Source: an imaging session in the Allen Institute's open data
# A still mouse, a wandering eye, and the cortical cells that follow it

One excitatory neuron near the surface of this mouse's primary visual cortex responds strongly to one photograph. A few minutes later it almost ignores the same photograph, and later still the response is back. The mouse is sitting still each time. The cell looks unreliable until its responses are laid beside the position of the eye, which is creeping sideways by a few degrees a minute.

More than a third of the picture-selective cells in this session depend on eye position in this way. A shift of about eight degrees changes their favourite pictures far more than forty minutes of viewing does. In this resting animal, a good part of what looks like slowly changing preference is probably a fairly stable cortex receiving a displaced image.

## The circuit and the experiment

Primary visual cortex (V1) receives the retinal image by way of the thalamus. The neighbouring lateromedial area (LM) is one of its main targets and an early step towards recognising objects. In both areas, each excitatory neuron responds to patterns within a limited patch of the retinal image, its receptive field. Local inhibition, recent stimulation and the animal's state then set how strongly it responds.

This Allen Institute session followed 477 excitatory cells in one adult male mouse, 279 in V1 and 198 in LM. Each area was imaged at four depths, near 80, 170, 270 and 365 µm, which run from the top of layer 2/3 to roughly layer 4 or upper layer 5. The cells carried the calcium indicator GCaMP6f and were sampled about 11 times a second. "Activity" below means calcium signals, which favour bursts and miss many single spikes.

The mouse had been trained to lick when a repeatedly flashed picture changed. On this day the spout was withdrawn and it only watched. The eight photographs were fairly new to it, having appeared in just one earlier session. For an hour they were flashed for a quarter of a second every three quarters of a second, with 356 changes of picture and 182 flashes left out. Five minutes of grey screen came before and after, and a short film, repeated ten times, ended the session.

The head-fixed mouse was free to run on a disc but did so during only 8% of flashes. For 82% it was at rest with a small pupil. Cortical activity peaked about 0.2 seconds after each flash began, and it was sparse: about 2% of cells gave a detectable calcium event on a resting flash. Over the hour, 354 cells (74%) distinguished among the pictures.

## A few degrees of eye position switch cells on and off

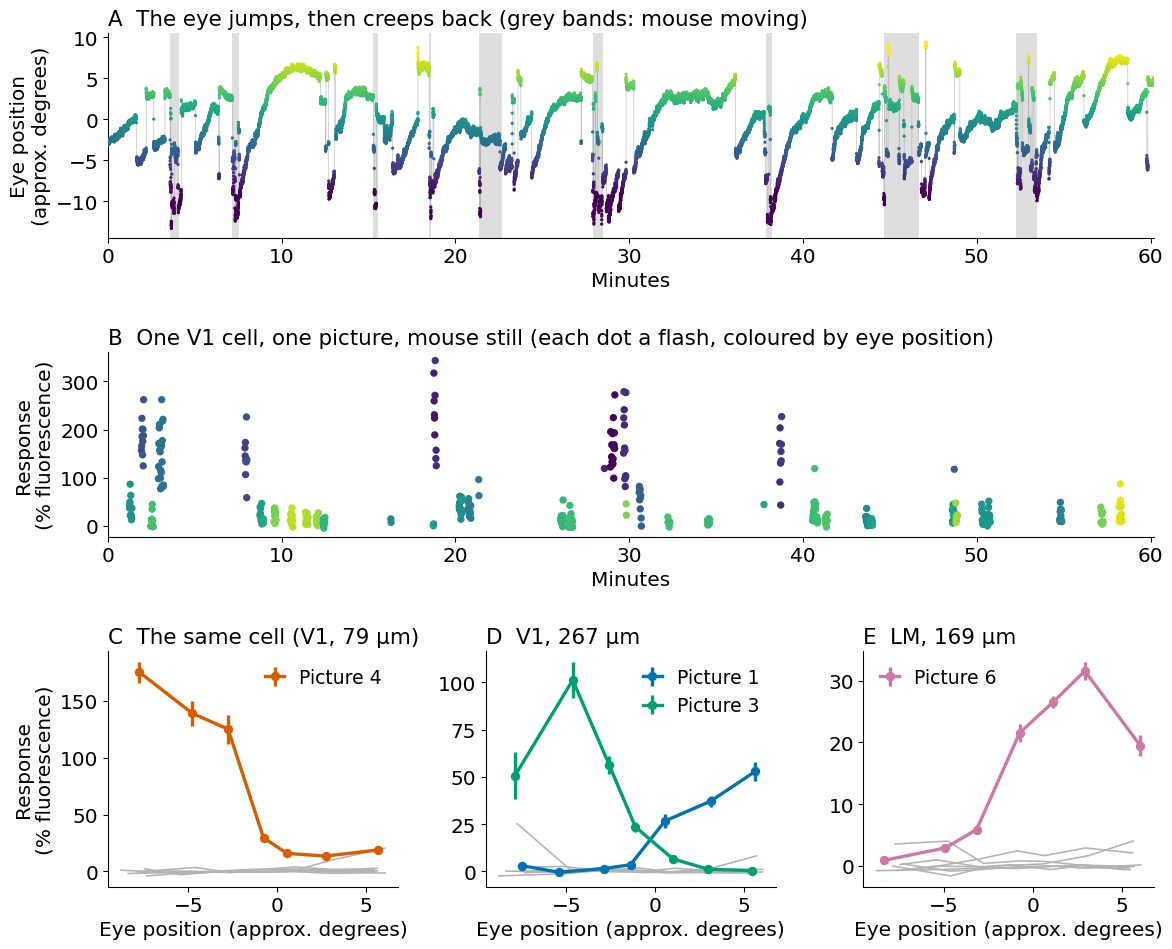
The eye made 122 quick horizontal jumps, or saccades, during the hour, typically of about 7 degrees (panel A). Between them it drifted, mostly in one direction, at a median of about 3 degrees a minute, and once went almost six minutes without a jump. Even at rest it ranged over about 12 degrees. These angles are estimated from the size of the eye in the video and may be underestimates.

With the mouse at rest, 128 of the 354 selective cells (36%) changed their picture responses with eye position, beyond anything explained by pupil size or elapsed time. About four would do so by chance. With the eye on its unfavourable side, a typical one of these cells gave only a sixth of the response it gave on its favourable side. The figure shows three of the clearest cases, with the other pictures in grey. One cell loses most of its response within about two degrees (B, C). Another trades one favourite picture for a different one (D). Most cells were far noisier: picture and eye position together explained only about 5% of the variation in single-flash responses of the average selective cell.

Two mechanisms could produce the dependence. A signal about eye position might turn the whole cell up or down. Or the picture might simply slide across the receptive field, carrying a suitable edge or texture in and out of it. The first predicts that a cell favours the same eye position for every picture, and it did not. A cell's best and second-best pictures favoured the same side in only 56% of cases, close to a coin toss, and hardly more often where the weaker response was also consistent. Its best picture, in contrast, favoured the same side in both halves of the hour in 92%. Activity on the grey screen did not share that side preference either (52%). The population's total response differed between the two sides by about a tenth or less. The eye mainly changed which cells responded.

Saccades supplied a natural test. On 22 occasions the resting mouse moved its eye partway through a run of one picture. In 21, the cells' rises and falls leaned towards the pattern predicted from their behaviour at other times (median correlation 0.27), and the new pattern was generally present on the first flash after the jump. The film showed the same dependence, although the mouse ran through most of it. Population responses to the same scene correlated at 0.24 when the eye was within a degree of its earlier position, and at 0.07 when it was more than six degrees away.

Bouts of movement tended to leave the eye on one side, so its position partly tracked how recently the mouse had moved. It also tracked small shifts of the brain under the microscope. About 110 cells kept the effect once both were allowed for. Stricter removal of the glow from surrounding tissue left 146. A sliding retinal image is the likely cause, and the scale fits other work: in anaesthetised mice, receptive fields average about 9 degrees across in V1 and 12 in LM (D'Souza and colleagues, 2022). Receptive fields were not mapped here, so this remains an inference.

## Preferences survive the hour better than they survive a glance

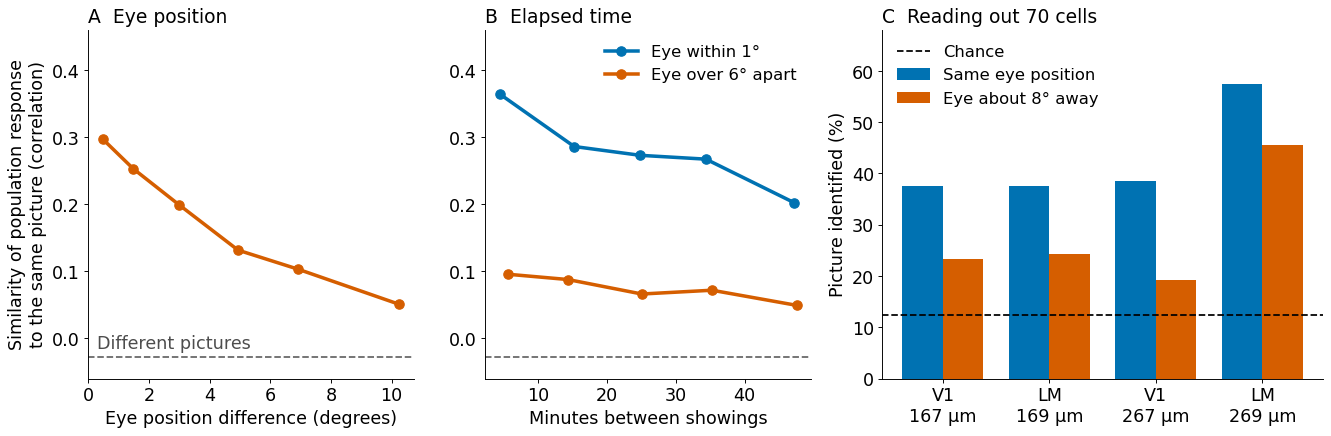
Between the first and last twenty minutes, 60% of selective cells kept the same favourite picture. That is about as many as sparse responses allow, since two randomly chosen sets of showings agreed for 62%. Between the two outer thirds of the eye's range, about eight degrees apart, only 38% kept their favourite. The 101 most dependable cells showed the same contrast: 92% held their preference across time, and 69% across eye position.

The population pattern evoked by a picture, averaged over one showing of about eleven flashes, grew steadily less similar to itself as the eye moved (panel A). Two showings less than ten minutes apart correlated at 0.36 if the eye was in the same place, and at 0.10 if it was more than six degrees away. Showings more than half an hour apart, with the eye back in the same place, still correlated at 0.23 (B).

Time therefore had an effect of its own, though a smaller one. Responses also shrank by about a quarter from the first third of the hour to the last. This could be habituation to pictures that were still fairly new. But resting fluorescence faded by 2 to 13%, depending on the plane, so bleaching or a slow change of focus may contribute.

Gradual change in sensory responses is often called representational drift, and changes in behavioural state are known to account for some of it (Sadeh and Clopath, 2022). This session shows how eye position can imitate it. Because the eye moved over minutes, it produced long spells of responding and long spells of silence that could easily be mistaken for plasticity.

## Tolerance to the shift varies from one group of cells to the next

A circuit that recognises things must cope with displaced images, and this population partly did. A simple weighted readout of all the cells identified the picture on 83% of single flashes, where chance is 12.5%. When it was fitted at one eye position and tested about eight degrees away, it still managed about 60%.

The sharpest contrast between the areas lay near 270 µm (panel C above, which shows the four best-sampled fields). Seventy V1 cells there fell from 39% correct to 19%, keeping only a quarter of their margin over chance. Seventy LM cells fell from 57% to 46%, keeping three quarters. This was not just because the LM cells had stronger signals. A smaller group of them, matched to V1's starting accuracy, still kept 70% of its margin.

That result suits the standard idea that later cells gain tolerance by pooling inputs from several positions. But the other fields show no simple step from V1 to LM, and no order of depths common to both. Near 170 µm the two areas were equally fragile, falling from 38% to 23% and 24%. Near 80 µm the ranking reversed, with V1 keeping 76% of its margin and LM about half. The few deepest cells, at or just below the main input layer, were tolerant in both areas: 26 in V1 kept about 70%, and 11 in LM about 90%. Eye-dependent cells made up 36% of selective cells in each area.

These differences need not reflect wiring. Each depth was sampled by one small field, and cells that happened to face a broad, smooth part of a picture would look tolerant without any pooling. Picture content did matter: in the most fragile V1 field, the shift reduced some pictures to chance while largely sparing others.

## Cells are most active when the mouse first stirs

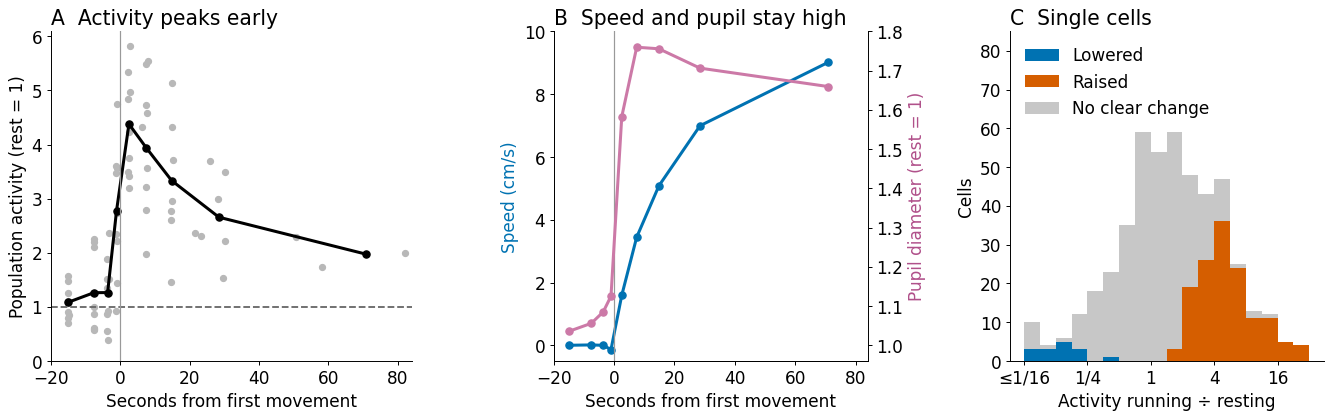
Running raised the population's activity to 2.7 times its resting level, or 2.6 times after allowing for eye position. The factor was 2.0 on a measure that also includes small calcium signals. Activity rose about as much in the grey gaps as during the flashes. The increase was unevenly shared (panel C). The median cell gained 1.6-fold, while 137 cells (29%) were clearly enhanced, typically more than fourfold. Only 16 were clearly suppressed, near the 12 expected by chance, although stricter removal of background glow raised that count to roughly 30 to 50. Enhanced cells were commoner in LM (36%) than in V1 (23%). They made up half of the small sample at the greatest depth, but only 14% of V1 cells at 167 µm. Individual cells were moderately consistent from one set of bouts to another (correlation 0.37).

The surprise was the timing (A, B; grey dots are single bouts). In the first 20 seconds of the nine movement bouts, activity was 3.8 times the resting level, with the mouse averaging under 4 cm/s. More than 40 seconds into a run it was only twice the resting level, although the mouse now ran at about 9 cm/s and its pupil was almost as wide. All three long runs showed this decline, the longest only slightly.

Forward travel was not even needed. Three bouts in which the mouse mostly shuffled in place raised activity about fourfold. Activity stayed near its resting level until about two seconds before the disc first moved, then nearly tripled as the pupil began to open. Saccades cluster at these moments, but the early boost was just as large on flashes with no recent saccade.

These cells seem to register the transition out of rest on top of a smaller, lasting effect of running. Other work suggests a mechanism. Noradrenergic and cholinergic axons in cortex both become active before a mouse walks; the noradrenergic activity then decays while the cholinergic activity persists (Reimer and colleagues, 2016). Those two inputs could supply the peak and the plateau, though neither was measured here.

## A changed picture gets one flash of extra activity

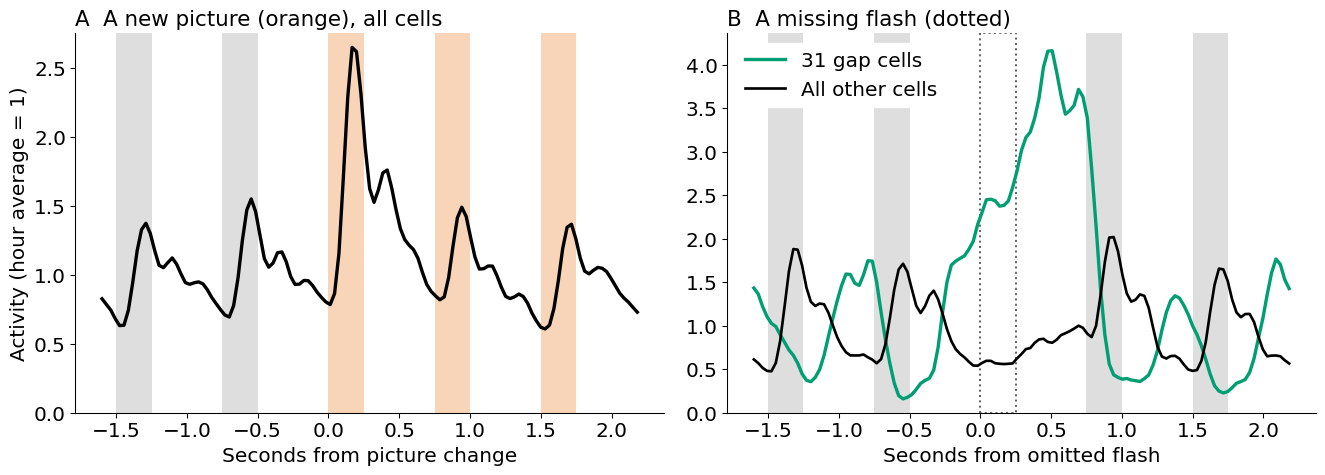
With no reward available and the mouse at rest, a changed picture still evoked 1.9 times the response of a well-repeated one (panel A shows all changes). The ratio was 1.5 on the measure that also includes small calcium signals. About three quarters of selective cells leaned this way. By the second flash the advantage was gone, and further repeats cost little more. The ratio held steady through the hour. It was somewhat larger in LM than in V1, 2.1 against 1.7, but that difference was within sampling error.

This is the familiar signature of stimulus-specific adaptation. One flash is probably enough to depress the synapses it uses, or to recruit inhibition against them, whereas a different picture arrives through fresher inputs. The cortex can therefore mark a change without the animal acting on it.

## A few excitatory cells fill the gaps

When a flash was left out, most cells simply lost their drive. But 31 cells (6%), 19 in V1 and 12 in LM, climbed to about 3.4 times their activity in the preceding flash cycle, until the next picture cut them off (panel B above). The rise also occurred with the mouse at rest, and cells picked on half of the omissions rose on the other half.

These cells might seem to announce a failed prediction, but they behave similarly when nothing is missing. Twenty-four of the 31 were more active late in an ordinary grey gap than during a flash, compared with 18% of other cells. Their climb was under way before the missing flash was due. Pictures that were followed by more activity in ordinary gaps also tended to be followed by more during omissions, a weak but consistent pattern seen in 25 of the 31 cells.

Nor are they merely cells that like a grey screen. During the long grey periods they were only about a quarter as active as during an omission. They seem to need a recent picture and then its absence. The simplest account is a slow rebound from the inhibition that each flash brings, which an omission allows to run on. With only one flash rhythm in use, familiar from training, a learned expectation cannot be excluded.

Similar ramps are known in VIP interneurons, which excite cortex indirectly by inhibiting other inhibitory cells. In that work the ramps appeared with familiar pictures and were rare in excitatory cells (Garrett and colleagues, 2020). Here a small excitatory group shows them on only its second session with these pictures.

## Without pictures, the cells stay active

The resting population was 85% as active on the plain grey screen as during the hour of flashes. That total hides a redistribution. The median cell was half as active on grey, or four fifths when small calcium signals are included, while about a third of cells were more active. A cell's activity in one condition predicted its activity in the other only loosely (rank correlation 0.27), though the two short grey periods agreed little better with each other (0.33). Running on grey roughly doubled total activity with little gain in the median cell, so movement can recruit a subset of cells without any picture.

Cells that liked the same pictures had almost no extra tendency to be active together on grey. Across pairs, similarity of preference correlated with spontaneous coupling at only 0.01, or 0.02 when preferences took eye position into account. Spontaneous coupling was more closely related, at 0.08, to the way pairs fluctuated together from flash to flash around their usual responses. What the two conditions share may be a common background input, such as arousal, more than a replay of the pictures. This is weak evidence against replay, however. There were only six minutes of quiet grey, and pairwise coupling itself barely repeated between the opening and closing periods.

Indifference among the pictures did not mean that a cell was blind. Of the 123 cells that did not distinguish the eight photographs, 68 responded reliably to particular moments in the film. Counting both stimuli, 88% of the recorded cells carried visual information.

## What this session adds

These results come from one mouse on one day, and this animal's eye may wander more than most. Within that limit, they separate three influences on an excitatory cell. The picture and the position of the eye select which cells respond, probably by setting what falls in each receptive field. A change of picture and the animal's emergence from rest raise activity by roughly one and a half to four times. An hour of viewing changes the cells' preferences comparatively little: when the eye returns to an earlier position, much of the earlier pattern of activity returns with it.

